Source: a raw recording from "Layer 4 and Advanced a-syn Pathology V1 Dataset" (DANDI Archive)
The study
Alpha-synuclein preformed fibrils, which seed Lewy-like aggregates, were injected into mouse primary visual cortex (V1). Neuronal calcium was then imaged in vivo, in layer 4 (Scnn1a-Cre:GCaMP8s mice, 3-6 months after injection) and at advanced pathology (Thy1-jRGECO1a mice, 11-13 months).

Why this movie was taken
It is one of many runs collected to follow V1 activity; it was not chosen for its content and may be uneventful. Live mouse 1001, 3 months after injection; fibrils or control is not stated. The run is labelled DG, read as drifting gratings; stimulus times are not stored. Two-photon GCaMP8s, mainly in layer 4 excitatory neurons, brightens when they fire; it does not label aggregates. Left: fluorescence, fixed contrast. Right: same field, dF/F over each pixel's 30th percentile in this clip, 0% black to +73% white; fine speckle is noise, embossed edges are tissue motion. 150 frames, 0-59.6 s, from raw frames 634-1233 of 1500 (10 Hz), 4 averaged per frame (0.4 s), so faster events are blurred. Rigidly aligned (shifts up to 5 px), smoothed; bleaching not corrected. Scale unknown; orientation may be rotated or mirrored.

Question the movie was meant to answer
Which cells, if any, change in fluorescence during this run, when and where, and are any changes isolated or shared between cells?

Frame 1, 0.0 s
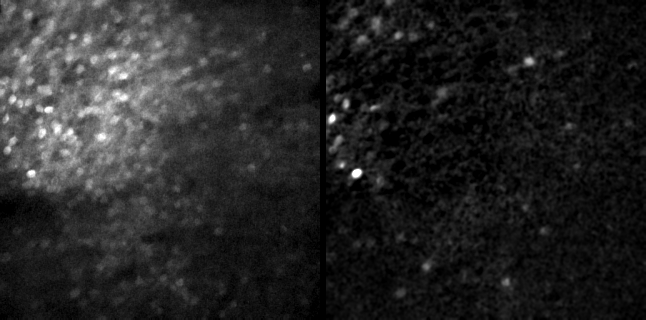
The tissue is a living sheet of mouse V1, where layer 4 excitatory neurons receive visual input from the thalamus and pass it mainly to layer 2/3. When one of these cells fires, calcium enters through voltage-gated channels and binds GCaMP8s, so its soma brightens and then fades as calcium is pumped out. In mouse V1, drifting gratings usually recruit subsets of cells tuned to orientation and direction, and the run asks whether firing here is private or shared. Alpha-synuclein seeding could disturb that balance, but neither treatment nor aggregates can be read from this movie.

At this moment activity is sparse. One neuron at the lower margin of the densely labelled patch is at or above the +73% ceiling, a second at the patch's outer edge is nearly as strong, and several neighbours and a few scattered cells elsewhere are weakly raised. Most somata, including many bright in raw fluorescence, sit near their own baseline, so their brightness probably reflects indicator level or resting calcium rather than current firing. The dimmer surrounding tissue still contains responsive cells; weaker expression, a different depth or overlying vessels could explain its dimness. A single frame cannot show whether the active cells started together.

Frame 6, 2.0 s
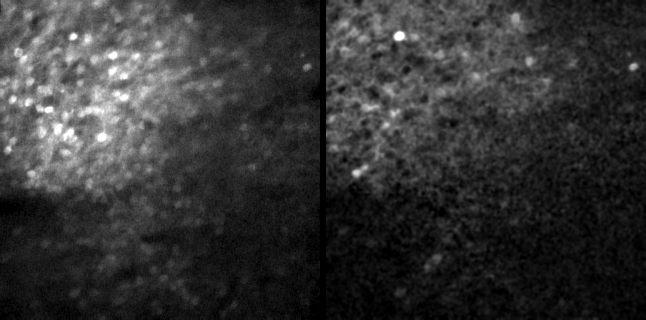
Activity passes between individual neurons, then the tissue around them brightens as well. The strongly active cell at the patch's lower margin declines over about 2 s, as expected when firing slows and calcium is cleared, and the outer-edge cell fades with it. Meanwhile a neuron in the upper part of the patch climbs from a weak signal to the ceiling by about 1.6 s and stays there. Another, far outside the patch, rises from about 0.4 s, peaks around 1.2-1.6 s and is already falling. Their different time courses argue against a single shared burst, though a stimulus change recruiting differently tuned cells remains possible.

From about 1.6 s, a diffuse rise spreads across the densely labelled patch, leaving dark, soma-sized gaps. This probably reflects calcium in the dendrites and axons of many labelled cells, a more shared signal than the bright somata give. Resting somata gain about as much light as the tissue around them and keep their contrast, so the gaps mean only that the same added light is a smaller fraction of an already bright soma. A change of focal depth is therefore a poor explanation.

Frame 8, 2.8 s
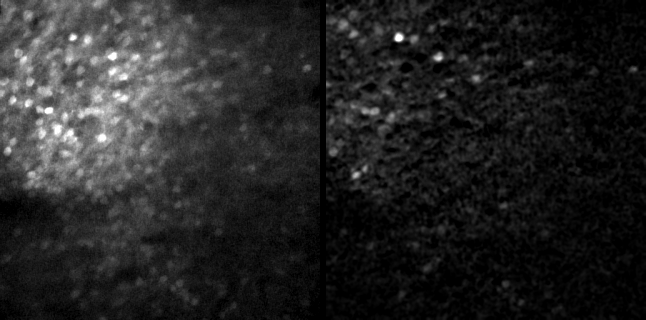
The shared component of the activity fades while a few neurons stay active on their own. The diffuse rise across the densely labelled patch becomes patchy by 2.4 s and is nearly gone at 2.8 s, so it lasted only about a second. That fits a brief volley of input and firing through many dendrites and axons, with calcium then cleared. Resting somata stay as distinct from their surroundings as before, so a focal shift contributes little, although embossed edges at 2.8 s show slight sideways movement.

The upper neuron remains at the ceiling, implying continued firing, although saturation hides any decline. Another neuron close by in the upper patch jumps from weak to strong by 2.4 s and dims slightly by 2.8 s; its onset comes as the diffuse signal wanes. The distant cell outside the patch is almost back to baseline. A small pair at the lower margin and a cluster midway up the patch stay moderately raised, so somatic activity is not simply following the diffuse signal.

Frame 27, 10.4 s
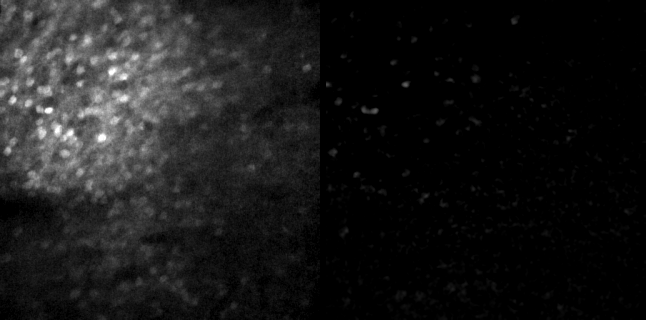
Activity moves through different small sets of neurons, with four shared rises, then nearly stops. The upper neuron fades gradually after 2.8 s, while a cell in the midway cluster reaches the ceiling by 3.6 s, weakens by 4.8 s, and is strong again at 7.2 s and at 8.8-9.2 s, when a weakly active neighbour also brightens strongly. At the lower margin, one cell flares at 5.2 s with short arms that are probably proximal dendrites filling with calcium.

The distant cell outside the patch brightens again at 5.2 and 8.8 s, each time with a shared rise. The diffuse signal returns at 3.2, 5.2, 7.2 and 8.8 s, roughly every 2 s. A repeated stimulus, a fluctuating cortical state or the animal's movements could each pace this, and so short a run cannot separate them.

At 6.0 s and again at 10.0-10.4 s, nearly all the tissue falls below its reference, the upper patch by about 12%. Resting somata keep nearly all their contrast with the tissue around them, whereas a focal shift would blur them and lost light would shrink that contrast in proportion. Reduced activity in dendrites and axons is therefore the likeliest main cause.

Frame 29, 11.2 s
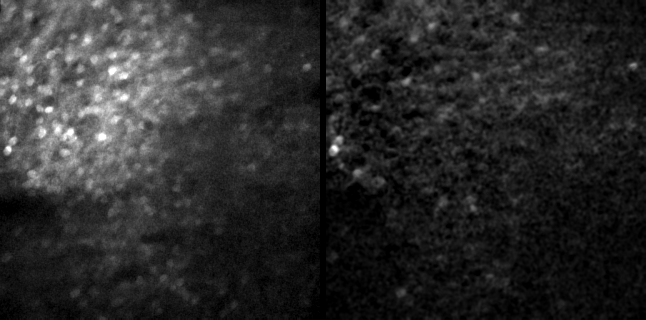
A small local group of neurons becomes active while a weak signal returns across the tissue. At the outer edge of the densely labelled patch, one cell rises from weak at 10.4 s to near the ceiling at 11.2 s, and an adjoining neuron brightens with it; the first is also visibly brighter in raw fluorescence. Such a climb over two frames fits repeated spikes adding calcium. Nearby lower-margin cells rise more modestly, so activity here is shared between neighbours, perhaps through common input, while the previously active midway pair falls back to baseline.

The diffuse signal returns by 10.8 s, even in sparsely labelled tissue, while many upper-patch somata look dark. They look dark only relative to their own high baseline: they gain the same amount of light as the tissue around them. That fits calcium returning to the neuropil over and under the somata better than tissue moving back into focus. The rise follows the one at 8.8 s by about 2 s, like those before it.

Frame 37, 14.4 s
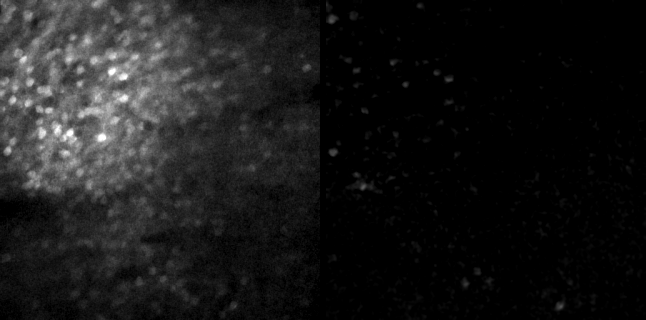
The outer-edge group winds down while a shared rise returns, then the tissue goes quiet again. The strongest outer-edge cell stays near the ceiling until 11.6 s, then falls, holds a moderate level to 13.2 s and is still weakly raised at 14.4 s. Its neighbour fades sooner. In mouse V1, jGCaMP8s fluorescence usually halves within a fraction of a second after a visual response ends (median 0.14 s; PMC10060165), so some firing probably continued in the first cell.

The diffuse signal wanes by 12.0-12.4 s, recovers widely at 12.8-13.2 s and is almost gone by 14.0 s. The distant cell brightens with it, and an upper-patch neuron shows a thin curved process above its soma, probably a dendrite carrying calcium.

This rise again follows the previous one by about 2 s. Repeated visual drive could pace the tissue this way, but so could fluctuating cortical state or movement, and nothing in the recording marks the stimulus.

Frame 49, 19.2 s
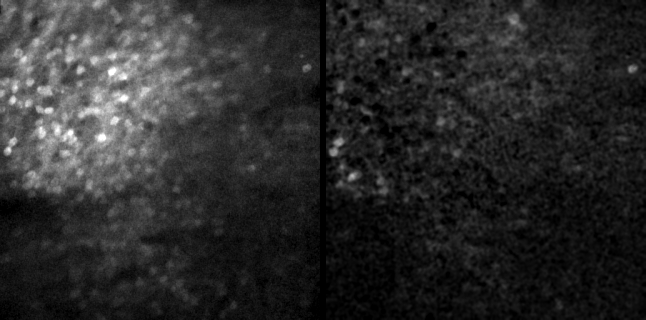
Shared rises keep coming while individual neurons hold their own timing. After the 14.4 s trough, the diffuse signal returns at 15.2 s, weakens by 16.0 s, returns widely at 16.8 s, falls to another trough at 18.0-18.4 s and is back at 19.2 s. The spacing still hovers around 2 s but is uneven, so a strict stimulus cycle is not evident. Sharp soma-sized gaps at 19.2 s accompany no blurring of resting somata, which gain as much light as the tissue around them, so neuropil activity explains this rise better than a focal shift.

The outer-edge cell nears the ceiling at 15.2 s, fades gradually to 18.4 s, and rises modestly with its neighbour at 19.2 s. A close upper pair is active at 16.8-17.2 s; one of them is the upper neuron that was bright in the first seconds. A lower-margin cell, the one that flared at 5.2 s, peaks at 17.2 s and outlasts the diffuse signal, which has gone by 17.6 s. The distant cell brightens at 16.8 and 19.2 s, with shared rises.

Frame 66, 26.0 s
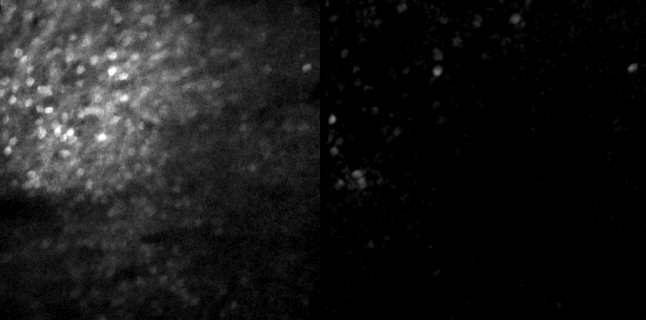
The broad signal rises and falls across the tissue, while small sets of neurons keep firing on their own schedules. It fades first in the upper patch by 20.4 s, returns everywhere at 20.8 s, drains from the sparsely labelled tissue by 21.6 s while the densely labelled patch stays raised, and dips briefly at 22.0 s. It returns in both at 22.4-22.8 s. Neuropil activity that differs between regions could produce this; resting somata keep their contrast throughout, so the streaky texture at 22.4 s probably reflects slight sideways movement.

A lower-margin neuron is strong at 21.6-22.4 s. At 22.8 s an outer-edge cell, the one that was bright at 0 s, jumps to near the ceiling, and two adjoining neighbours rise more modestly in the same frame; it then fades slowly. Common input could recruit such neighbours together. The distant cell peaks with the shared return at 20.8 s and again at 24.8 s, when the shared signal is weak, so it is not tied to it.

At 26.0 s almost all the tissue falls below reference, yet an upper neuron with a short process, a lower-margin cluster and the distant cell stay raised. Their calcium is therefore not simply following the shared signal, and residual firing is likely.

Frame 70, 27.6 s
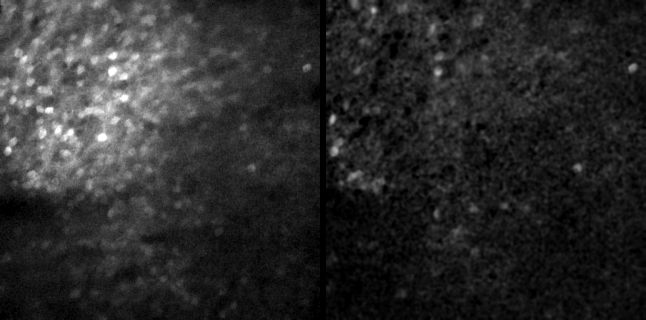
The tissue comes out of its trough gradually while a few neurons stay active through it. The diffuse signal begins returning in the sparsely labelled tissue by 26.8 s, is above reference there at 27.2 s, and reaches the upper patch only at 27.6 s. Neuropil recruited unevenly across the field could do this. A tilted tissue plane settling back into focus fits less well, because resting somata in the upper patch stay distinct and gain as much light as their surroundings.

The upper neuron brightens slightly by 26.8 s, before the shared rise, so its calcium probably reflects its own firing. Its short process is no longer visible, which could mean that calcium cleared sooner from the thin dendrite or that the tissue shifted a little. A patch neuron near the sparse tissue is weakly active only at 26.4-26.8 s, and another, well outside the patch, from 26.8 s onward. The distant cell dims by 26.8 s and is bright again at 27.6 s, with the shared return.

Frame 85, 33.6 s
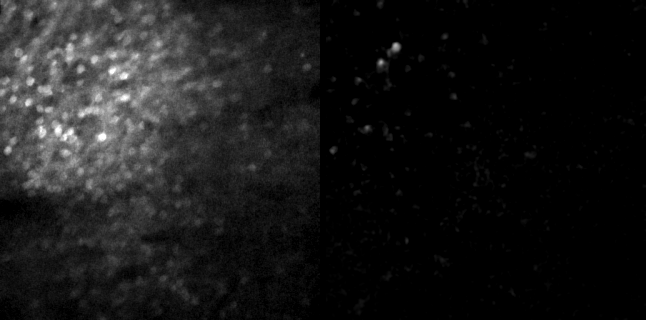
Two strong shared rises sweep the tissue, and activity then passes to other neurons as it quiets. The diffuse signal surges at 28.0 s, drops within a single frame, and surges again at 29.2 s, each time lifting the upper patch about 13% and the sparse tissue as much. Such fast swings suit brief volleys of input through many dendrites and axons. In the upper patch, a neighbour of the active neuron switches on at 28.0 s, ahead of the second surge, peaks at 28.4 s as the diffuse signal drops, and then fades gradually. The outer-edge cell reaches the ceiling by 29.6 s and stays there through 31.6 s, while its adjoining neuron joins clearly at 30.4 s; prolonged firing with partly shared input would explain this.

The distant cell is at or near the ceiling at 29.2-30.4 s but close to baseline by 31.6 s, as the diffuse signal fades first in the upper and sparsely labelled tissue. The lower patch follows by 33.6 s. Reduced firing in different parts of the neuropil probably explains most of this, since resting somata stay sharp. Two other upper neurons brighten during this decline, one by 32.8 s and the second by 33.2 s, and both stand out in the trough at 33.6 s, so their firing probably rises independently.

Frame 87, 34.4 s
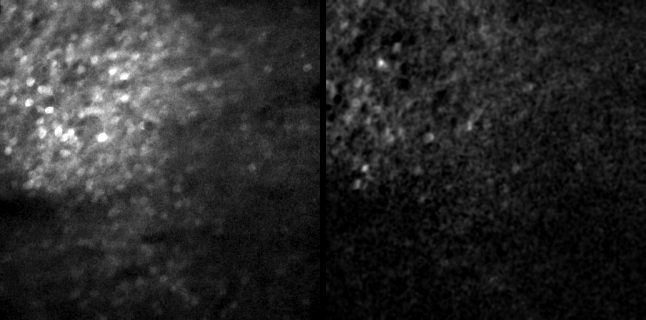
The tissue leaves its trough within about 0.8 s, and the return probably reflects renewed activity in many dendrites and axons. The weak diffuse signal appears first in the sparsely labelled tissue and lower patch at 34.0 s and spans the whole densely labelled patch by 34.4 s, the same order as after the 26.0 s trough. Staggered neuropil recruitment could repeat this way. Refocusing of a tilted plane is less likely: nearly all upper-patch somata brighten in raw fluorescence, by the same amount as the tissue around them, and the soma-sized gaps mark cells whose bright baseline makes that gain proportionally small.

The two upper neurons now separate. The one brighter at 33.6 s fades to weak by 34.4 s while its neighbour strengthens, so their calcium is not tightly coupled. Two cells farther down the patch brighten at 34.0 s, before the broad return there is complete, and a lower-margin pair joins by 34.4 s, so their firing may begin at different times.

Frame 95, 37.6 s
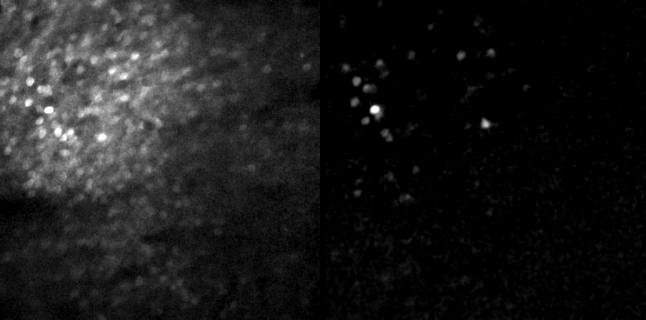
A local group of neurons becomes active together midway up the densely labelled patch and outlasts the changes in shared signal. Its leading cell, the one that was bright in the midway cluster at 3-9 s, climbs from weak at 34.4 s to the ceiling by 36.0 s and is still there at 37.6 s, while several neighbours rise more modestly. Their distinct soma outlines argue against mere light spread from the bright cell; common input or local excitation could recruit them. By 36.4 s a thin process is faintly visible above the leading cell, probably a dendrite filling with calcium.

Elsewhere the upper neuron and lower-margin pair fade. At the patch edge, one neuron dims as a close neighbour climbs, so proximity alone does not synchronize them.

The tissue falls into troughs at 35.6 and 37.6 s, each 2 s after the one before. The latest drop takes about 0.4 s and includes sparse tissue. Resting somata keep about 97% of their contrast while the tissue around them falls by several percent more, so reduced neuropil activity probably dominates and lost light can be only a small part.

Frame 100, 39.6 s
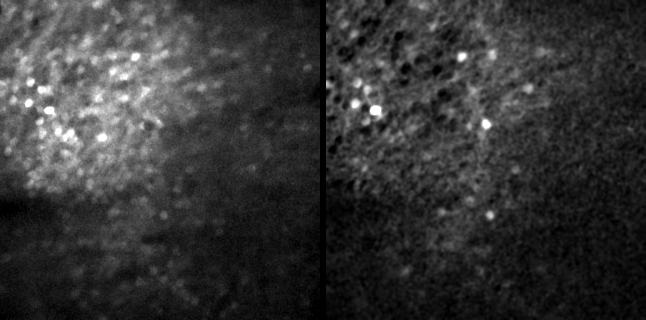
The active group's calcium dips along with the tissue, then recovers in two steps. By 38.0-38.4 s nearly everything is below reference; the leading cell of the midway group falls from the ceiling to about +44%, and by 38.8 s it and its neighbours brighten together. The dip is probably real. Resting somata lose only about 6% of their contrast, whereas the group's neighbours lose more than a quarter of their brightness above the surrounding tissue. Lost light could therefore explain up to about half of the diffuse fall but little of the group's, and a shared drop in input to both is plausible.

The second step, between 39.2 and 39.6 s, brings a broad diffuse rise with streaks and sharp soma-sized gaps in the upper patch. Resting somata gain about as much light as the tissue around them, so neuropil activity probably drives this rise, and the streaks point to a small movement.

Some neurons do more than recover. An upper neuron, fairly weak at 37.6 s, is strong from 38.8 s, and a cell well below the patch appears then too, suggesting new firing. The midway group is still active, but its lower pair has faded into the background, so its members do not stay coupled.

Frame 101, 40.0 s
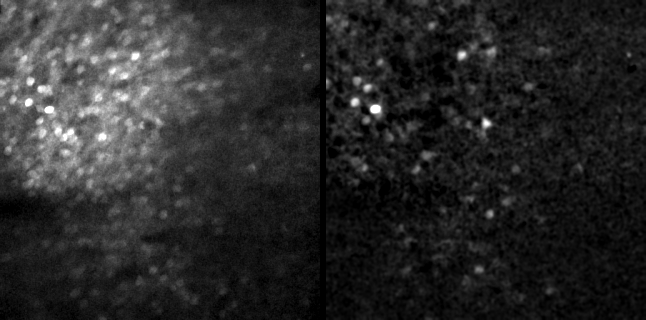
The shared rise collapses within about 0.4 s, leaving a few neurons still carrying their own calcium signal. The diffuse signal falls across both the densely labelled patch and the sparse tissue. GCaMP8s can decay quickly enough for waning neuropil activity to do this (in mouse V1, a median half-decay of 0.14 s; PMC10060165). Resting somata lose as much light as their surroundings and keep their contrast, so the gaps fade simply because the diffuse signal does, and a focal shift is not needed. An active cell at the patch edge changes from rounded to triangular, but it was also brightest when rounded, so this says little about depth.

The midway group's leading cell stays at the ceiling and its neighbours remain clearly raised, so their activity outlasts this collapse. The upper neuron dims only modestly, while a weaker cell outside the patch fades. A close pair in the lower patch and a cell far below it now stand out weakly; they may be starting to fire, or may only be unmasked as the diffuse signal falls.

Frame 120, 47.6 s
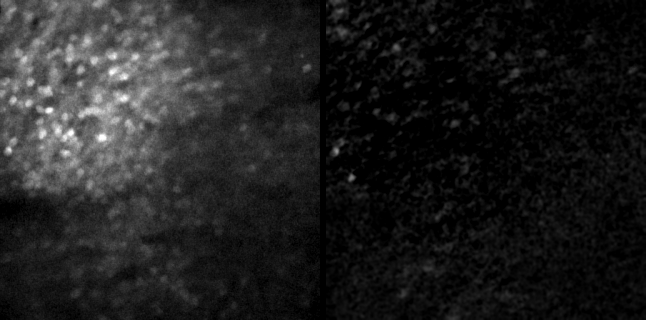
The midway group breaks up, leaving its leading cell to sustain activity almost alone. Its neighbours fade by 41.6 s. The leading cell dips from the ceiling to about +43% through a deep trough at 42.4-43.2 s, is near the ceiling again from 43.6 s, and falls steadily between 45.2 and 46.4 s. That span far exceeds GCaMP8s decay (in mouse V1, half-decays up to 0.67 s; PMC10060165), so the cell probably kept firing, though not evenly. Resting somata keep at least 96% of their contrast in the trough, so lost light cannot explain so deep a dip; the cell's firing probably slackened with the shared signal.

Other neurons take turns. In the upper patch, a weak neighbour of the active neuron reaches the ceiling at 44.0 s, while that neuron is only moderate. At 45.2 s an elongated neuron beside the leading cell is bright, with a short arm that is probably a dendrite. A cell far outside the patch flares at 40.8 and 46.4 s; it stays bright at 41.2 s as the tissue around it drops below reference, so its firing is probably its own.

By 47.6 s most tissue is quiet, with two outer-edge cells modestly raised; resting somata lose some contrast and streaks appear, so slight defocus or movement contributes here.

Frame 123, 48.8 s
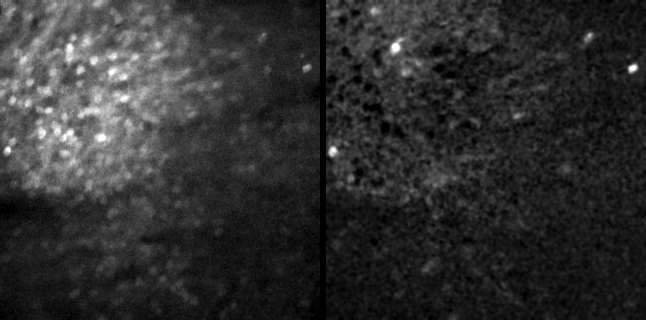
Several widely separated neurons become active as the tissue leaves its trough, but they follow different time courses. A cell far outside the patch is already strong at 48.0 s and reaches the ceiling at 48.4 s, when a second distant cell appears. An upper-patch neuron climbs steadily from weak at 47.6 s to the ceiling at 48.8 s; it is one of the two upper neurons that separated at 34.4 s. An elongated cell beyond the patch peaks at 48.0-48.4 s and is fading as that neuron peaks. Of the two outer-edge cells, one strengthens while the other changes little. A shared drive could begin this episode, but each cell probably responds with its own firing.

The upper neuron's short process brightens along with its soma, which fits calcium filling a proximal dendrite better than focus alone.

The diffuse signal again reaches sparse tissue before the lower patch. Resting somata also regain several percent of contrast between 47.6 and 48.8 s, so tissue settling back into focus contributes here alongside any staggered neuropil activity.

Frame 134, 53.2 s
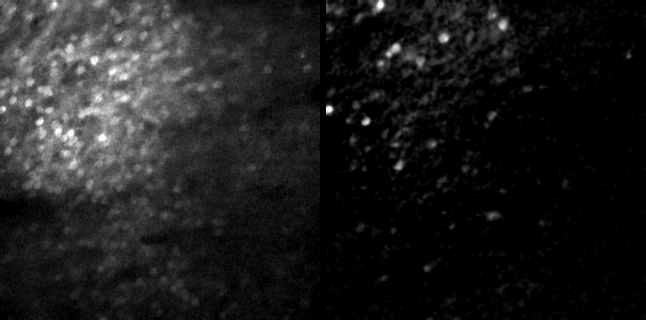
Firing passes between adjacent upper-patch neurons around a brief jolt of the tissue. The upper neuron stays strong to 49.6-50.0 s and falls by 50.4 s. A close neighbour reaches the ceiling by 51.2-51.6 s, then fades by 53.2 s as the first recovers. These are the same two neurons that took turns at 33-34 s, which makes separate recruitment of each more likely. Movement exaggerates the first cell's drop, but it is still weak at 51.6-52.0 s, when the tissue is largely sharp again.

The two distant cells and the outer-edge cell are fading by 49.6 s, when the diffuse signal peaks, so their activity leads this shared rise. At 50.0-51.2 s the tissue shifts sideways and somata smear along one direction, losing up to about a quarter of their contrast. The deep soma-sized gaps and apparent neuropil surge at that moment are therefore largely movement rather than calcium.

By 53.2 s the sparse tissue is far below reference, yet cells at the patch's upper and outer edges, bright since about 51-52.4 s, remain strong, and two more patch neurons stand out. With the tissue sharp again, most of these probably reflect firing.

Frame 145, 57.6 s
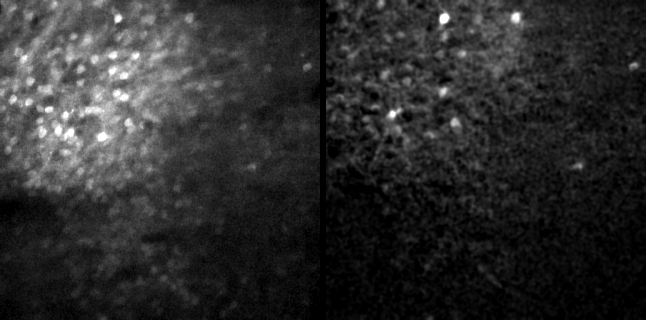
Firing passes from one upper-patch neuron to its close neighbour, while separate cells lower in the patch take turns. The first is at the ceiling at 53.6-54.4 s. Its neighbour flares at 54.8 s, dips, then holds the ceiling from 56.0 to 57.6 s as the first fades, so probably each is recruited separately. Nearer the outer edge, two adjoining cells are bright from 53.6 s, but one is weak by 54.8 s and the other fades more slowly. Midway up the patch, one cell peaks at 56.0 s while a second rises only modestly then and more strongly by 57.6 s.

The tissue hits deep troughs at 54.0 and 55.2 s. In the second, resting somata keep about 94% of their contrast although the tissue around them falls about 11%, so reduced neuropil activity probably outweighs lost light. The diffuse signal then returns through the sparse and lower tissue before the upper patch.

At 57.6 s, an upper-edge neuron reaches the ceiling with this shared rise. A bright patch neuron shows a short arm and perhaps a faint longer process; it is the elongated neuron that was active at 45.2 s with a similar arm. The arm is probably a dendrite that carries calcium when this cell fires.

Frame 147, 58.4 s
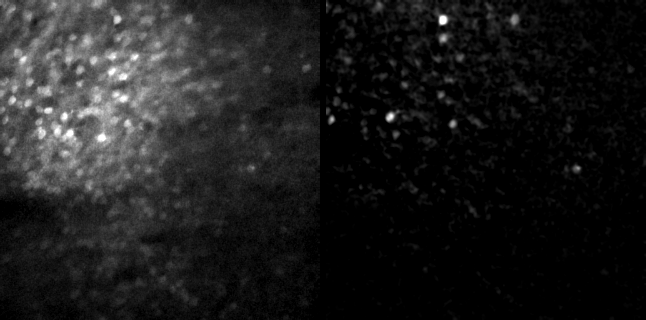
The shared signal collapses over about 0.8 s and exposes a few neurons that keep firing on their own. It drops first in the sparse tissue and lower part of the field at 58.0 s, then in the upper patch by 58.4 s. Resting somata lose about as much light as the tissue around them and stay distinct, so waning neuropil activity is the likelier cause than a plane shifting through focus. One midway cell brightens for a single frame at 58.0 s and is dim again at 58.4 s, probably a brief burst, although slight movement also changes its outline.

The upper neuron holds near the ceiling while the upper-edge neuron, equally bright at 57.6 s, fades to moderate, so the two were not locked together. A close neighbour of the upper neuron keeps a moderate signal as the tissue darkens around it. An outer-edge cell, the one that was bright at 0 s and 22.8 s, flares at 58.0 s against the falling shared signal and is already fading at 58.4 s, so it probably fires separately. The neuron with the short arm stays bright while its arm almost disappears, perhaps because calcium clears faster from a thin dendrite.

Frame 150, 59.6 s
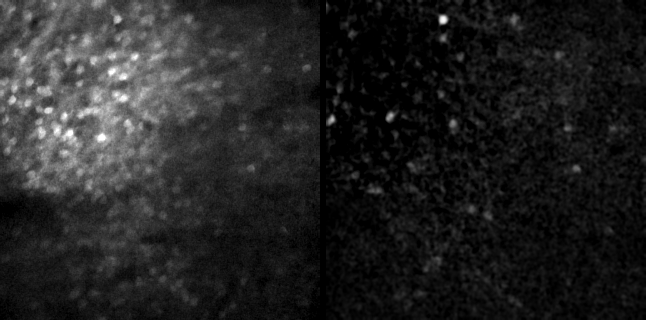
The tissue falls into a last trough and begins to recover while one neuron keeps a strong but waning signal. By 59.2 s nearly everything is below reference, yet the upper neuron is still above +60% at 59.6 s. In raw fluorescence its brightness above the surrounding tissue has fallen by more than a third since about 57 s, a decline hidden at first by the display ceiling. So slow a fall still implies continued, slackening firing. Its close neighbour fades over the same interval. The neuron with the short arm also dims, while a midway cell stays weakly raised.

At 59.6 s the diffuse signal returns in the sparse tissue but not yet in the densely labelled patch. A cell outside the patch nearly vanishes in the trough and reappears weakly with this return. The outer-edge cell also fades and then returns more strongly, a change much larger than that of resting somata, so it probably fires again.

Over the minute, strong somatic activity was mostly confined to single cells or small local groups. The field-wide changes are probably mainly shared neuropil activity, with movement dominating only around 50-51 s, and neither their drive nor any fibril effect can be identified here.

